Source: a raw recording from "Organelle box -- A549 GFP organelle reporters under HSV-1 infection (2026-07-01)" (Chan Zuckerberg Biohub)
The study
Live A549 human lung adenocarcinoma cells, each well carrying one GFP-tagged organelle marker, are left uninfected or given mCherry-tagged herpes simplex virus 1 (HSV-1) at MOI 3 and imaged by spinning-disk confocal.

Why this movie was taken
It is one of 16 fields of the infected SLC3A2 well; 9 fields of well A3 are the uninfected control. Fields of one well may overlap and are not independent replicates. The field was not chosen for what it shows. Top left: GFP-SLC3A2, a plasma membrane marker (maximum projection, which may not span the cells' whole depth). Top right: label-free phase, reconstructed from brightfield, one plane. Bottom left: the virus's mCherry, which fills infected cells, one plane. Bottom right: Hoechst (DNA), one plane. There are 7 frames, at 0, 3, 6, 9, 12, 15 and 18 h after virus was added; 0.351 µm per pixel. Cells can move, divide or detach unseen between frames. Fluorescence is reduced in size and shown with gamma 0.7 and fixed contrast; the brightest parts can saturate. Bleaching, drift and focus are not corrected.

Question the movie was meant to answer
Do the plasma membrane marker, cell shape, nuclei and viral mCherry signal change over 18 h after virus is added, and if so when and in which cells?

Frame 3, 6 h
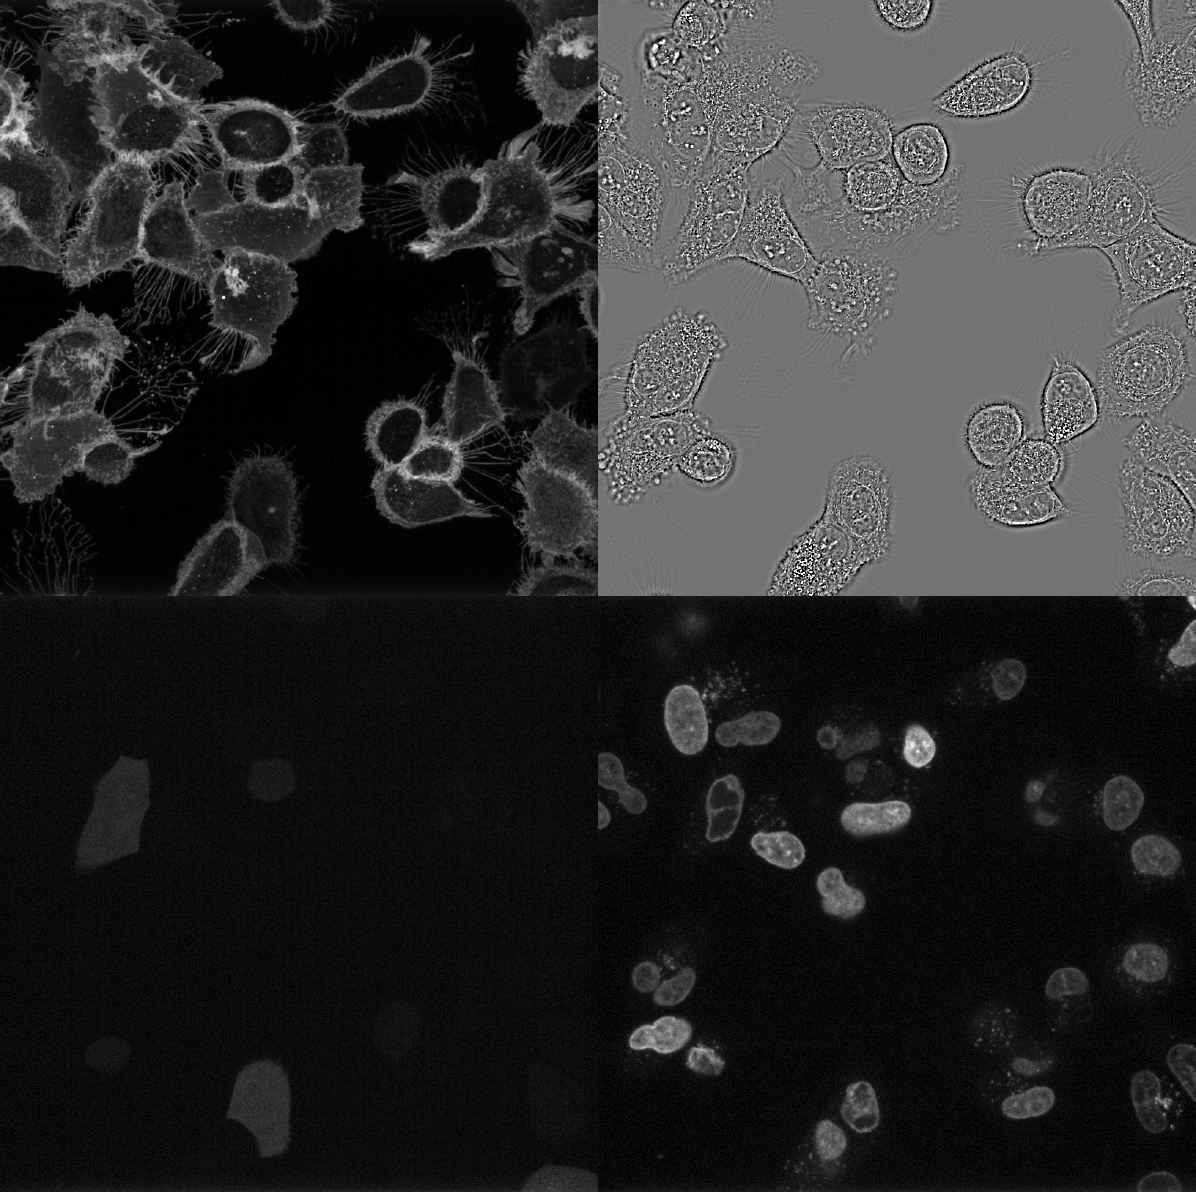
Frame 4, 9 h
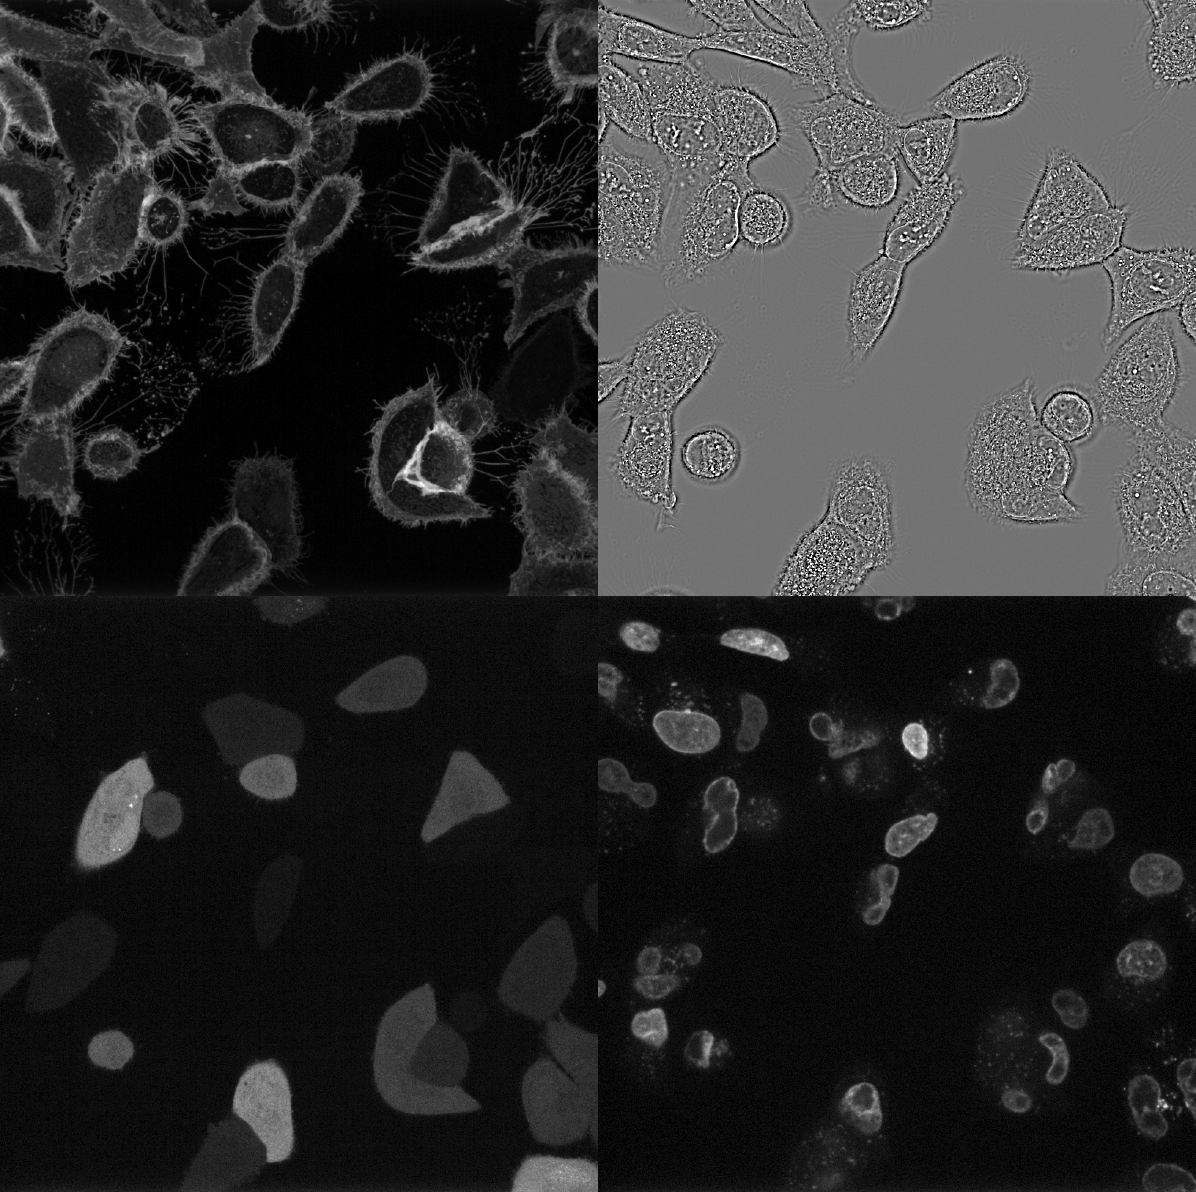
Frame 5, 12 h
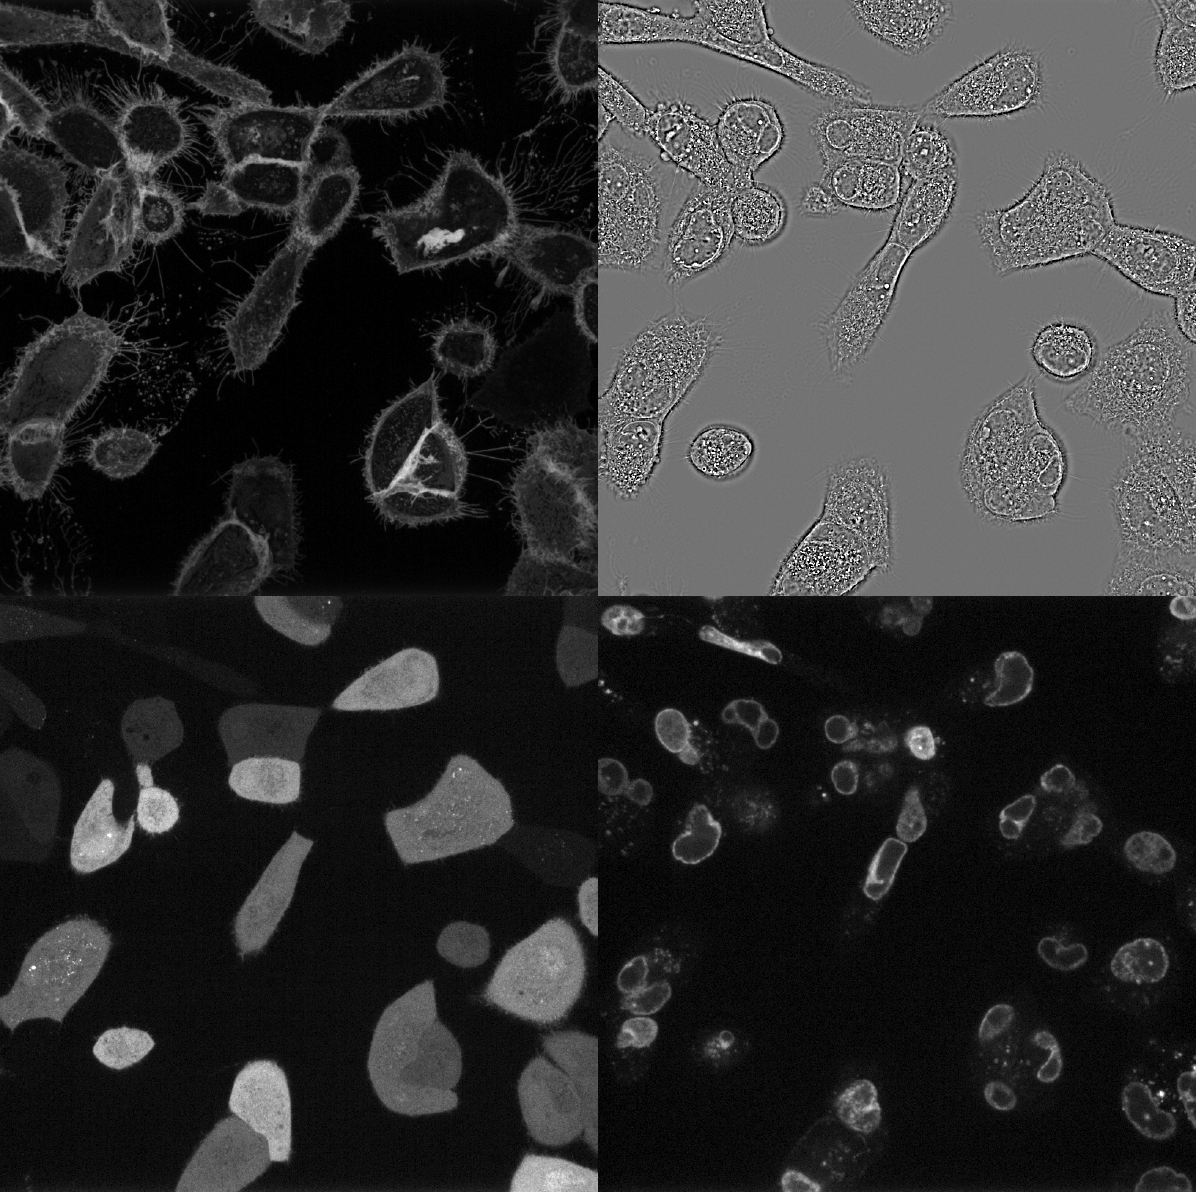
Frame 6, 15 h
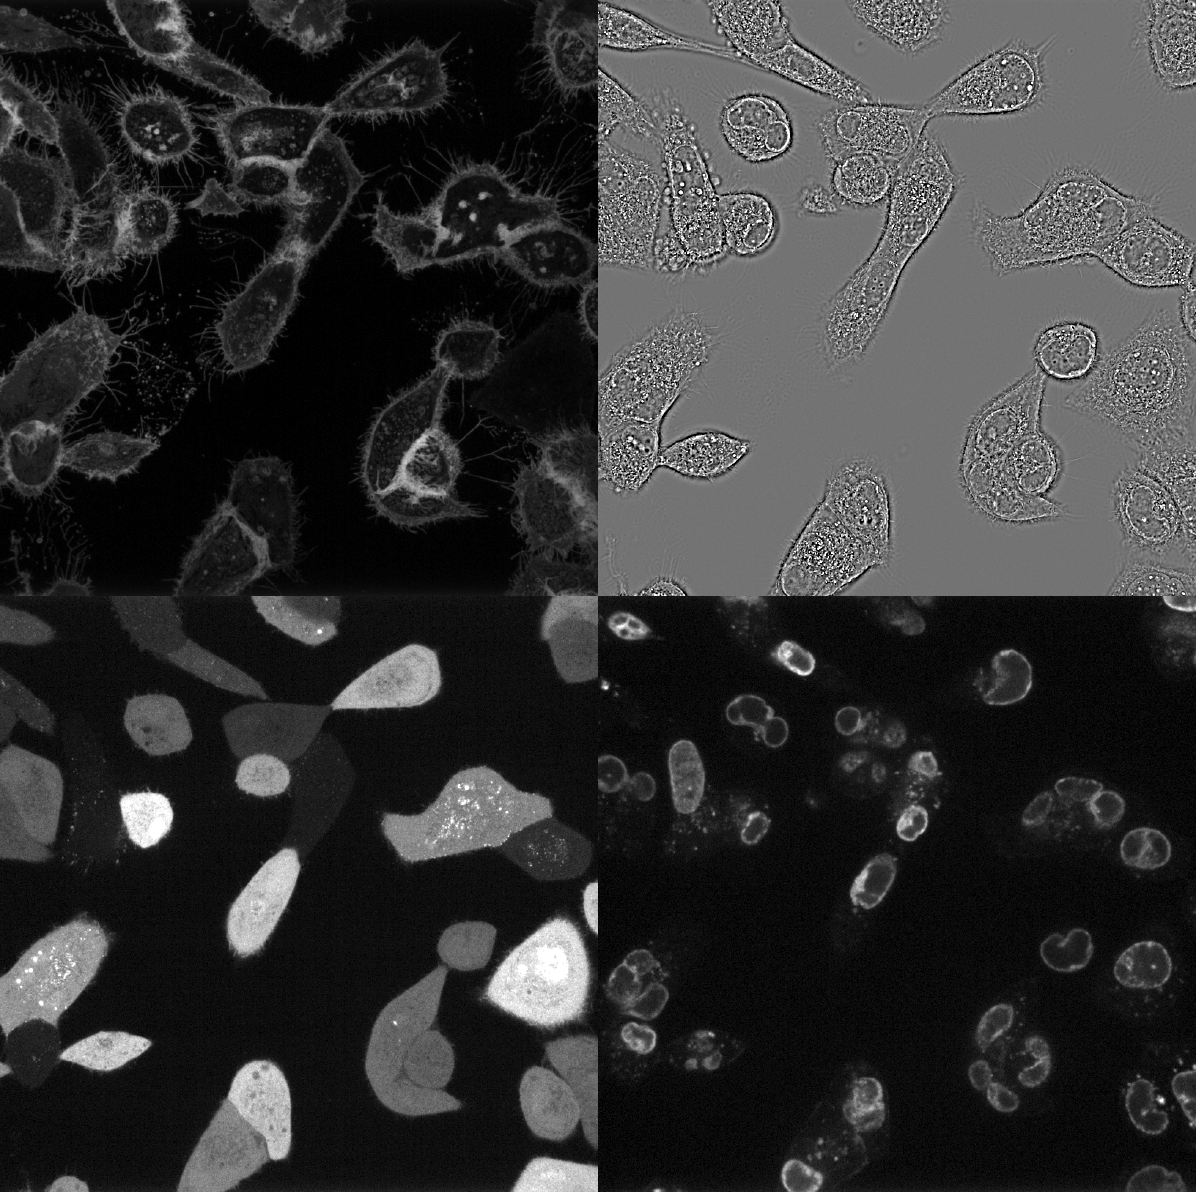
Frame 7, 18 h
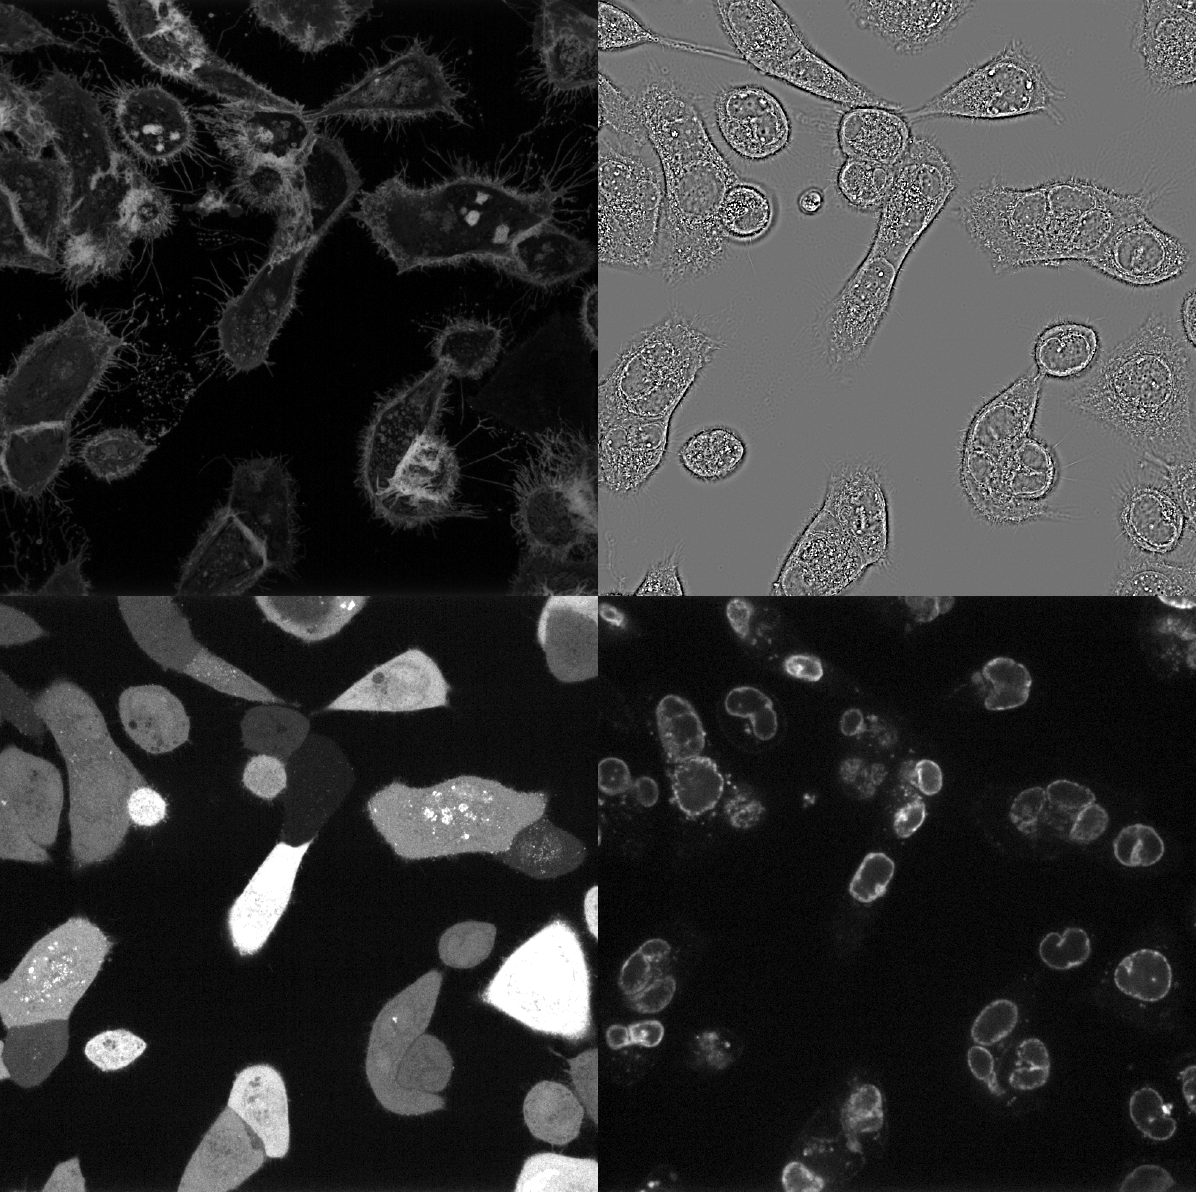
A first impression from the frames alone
A wrapped cell stays separate inside a probable syncytium behind an SLC3A2-rich wall. The crescent probably formed by fusion between 6 and 9 h, so it should be fusion-competent. Even so, it encloses a third cell through 18 h with a persistent mCherry step, and the interface becomes a dense SLC3A2 mesh while the enclosed cell stays a rounded disc. The same small island already had strong SLC3A2 contacts and a bright patch at 0-3 h, so the wall may be partly inherited rather than newly built. Entosis-like partial internalisation, a narrow pore with slow mixing, or a contact lacking working glycoproteins are all possible. The rise of the wrapped cell to about three quarters of the crescent's level could be its own expression or slow transfer.

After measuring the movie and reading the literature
An unfused infected cell nestled against fused neighbours
After two herpes-infected cells apparently fused into a crescent, a third infected cell sat pressed into its hollow from 9 to 18 hours without visibly merging, most simply a neighbour that did not fuse rather than a cell being swallowed.

What cannot be tested comes first: exchange between the cells, their arrangement in depth, and why they did not fuse. The movie has one mCherry plane and 3 h gaps.

Three A549 cells share a bright SLC3A2 junction when virus is added. At 6 h they are rounded and, of the two that will form the crescent, only the left shows mCherry. By 9 h these two form one crescent with near-uniform mCherry, and at least two nuclear profiles appear in it from 12 h. Fusion is well supported, though unseen.

The third cell stays separate in 4 of 4 frames from 9 to 18 h, at 0.46, 0.68, 0.79 and 0.73 of the crescent level. The step is also present when nucleus is compared with nucleus. So the observation is confirmed. The wording needs narrowing: the cell is nestled, with about 60% of its rim on the crescent and 40% on open medium, without progression. The SLC3A2 ridge dims from about 784 to 600, yet rises relative to the falling free edges, so it is retained rather than plainly built. Uninfected fields also have bright ridges, and the maximum projection may add surface folds to the mesh.

The rise in the third cell can be its own expression: in two other fields an adjacent cell overtakes its neighbour across a persisting line. Against that reading, the gap here narrows between 12 and 15 h (73 to 51) before reopening to 67. Slow or intermittent transfer is therefore unlikely but not excluded.

Of four probable syncytia picked by eye in three fields, two hold an unfused cell in a pocket and all four have an unfused neighbour. The second pocket, in B_3_2, follows the same sequence, but its inner cell is largely detached by 18 h, unlike progressive entosis. Also in B_3_2, a large syncytium takes in one neighbour by 15 h (14 beside 182, then 254 beside 281), while another cell touching it at 18 h stays at 68 beside about 400. Fusion in this well is thus partial and variable. All fields share one well.

The best explanation is ordinary: incomplete fusion leaves an infected neighbour in the concave corner of a two-cell syncytium. The nearest paper opened, PMC5962101, describes regulated, partial HSV-1 fusion; what remains is a time-lapse example of this geometry, seen twice. The record has no paper, and my literature search ended early. The archive's GFP stacks could separate overlap from enclosure; photoconversion would test a pore.

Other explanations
1. Narrow pore or slow mixing, about 10%. FOR: ratio 0.46 to 0.80 and the gap narrowing at 12-15 h. AGAINST: gap reopens at 18 h and the wrapped level is flat at 15-18 h (+1.4, 95% -9 to +13), bounding exchange near 0.06 per h if loss, bleaching and focus change are ignored. With loss or an intermittent pore it is not excluded.
2. Contact-specific resistance to fusion (glycoprotein, receptor or the ridge as barrier), about 12%. FOR: another B_3_2 syncytium takes in one neighbour by 15 h and the right-hand cell appears joined by 18 h, so fusion can still occur late; the ridge is relatively enriched. AGAINST: all 4 syncytia picked have unfused neighbours, so no special barrier is needed; ridges occur without infection.
3. Entosis-like internalisation, about 5%. FOR: crescent host and rounding cell. AGAINST: 40% of the rim exposed without progression; no vacuole seen; B_3_2 counterpart largely detached. Out-of-plane enclosure is untested.
4. Crescent is two unfused cells of equal level, about 3%. FOR: an SLC3A2 line reaches its edge at 12-18 h. AGAINST: no mCherry dip or step across it, from unequal parents.

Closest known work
Nearest opened: PMC5962101 (passages), HSV-1 fusion in Vero cells: salubrinal-treated wild-type infection forms syncytia, fusion depends on MOI, and fusion is incomplete when counted. Same: regulated, partial HSV-1 fusion. Differs: fixed, counted syncytia; no wrapped unfused cell and no SLC3A2 in passages read. Left as new: only a time-lapse example of an infected neighbour staying separate in a syncytium's pocket (2 examples, one well).
PMC13556964 (opened, passages): review; clinical HSV-1 isolates rarely form syncytia, mutants in gB, gD, gK, UL20, UL24 do; cites gK/UL20 inhibition of fusion. No wrapped cell in passages read.
PMC10907354 (opened, passages): entosis review; engulfed cell in a large vacuole, crescent outer nucleus, release possible. Full enclosure is not shown here.
Not opened, abstracts only: PMC7539533 (HSV-1 surface remodelling; SLC3A2 not checked); PMC10507024 (SARS-CoV-2 receptor clusters promote fusion); PMC2646142 (fusion-pore expansion).

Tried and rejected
'The gap never closes' (my first draft): withdrawn, it narrows at 12-15 h.
Nuclear exclusion as cause of the step: rejected, nucleus-to-nucleus step at all four times; the 18 h wrapped cytoplasm reading (33, 69 pixels) is mask edge and discarded.
Engulfment: contact fraction flat; outlines approximate at the pointed corner, and B_3_2 9 h outline ragged.
Wall-building: absolute ridge falls, relative ridge rises, so neither simple building nor simple fading.
Artefacts: the GFP maximum projection can merge surface folds with the true interface and could produce the mesh over the disc and the line across the crescent. It cannot produce the mCherry step, which is single-plane, but a single plane can hide overlap above or below. Bleaching, focus and gamma rounding could alter small changes such as the 12-18 h gap. No spatial averaging across cells was used; the example was selected by the first reader.
Dorsal GFP: 0 h left disc missed the cell, unused.
Field patch statistic: bright ridges not infection-specific.
Literature search incomplete: checks returned no searches left.

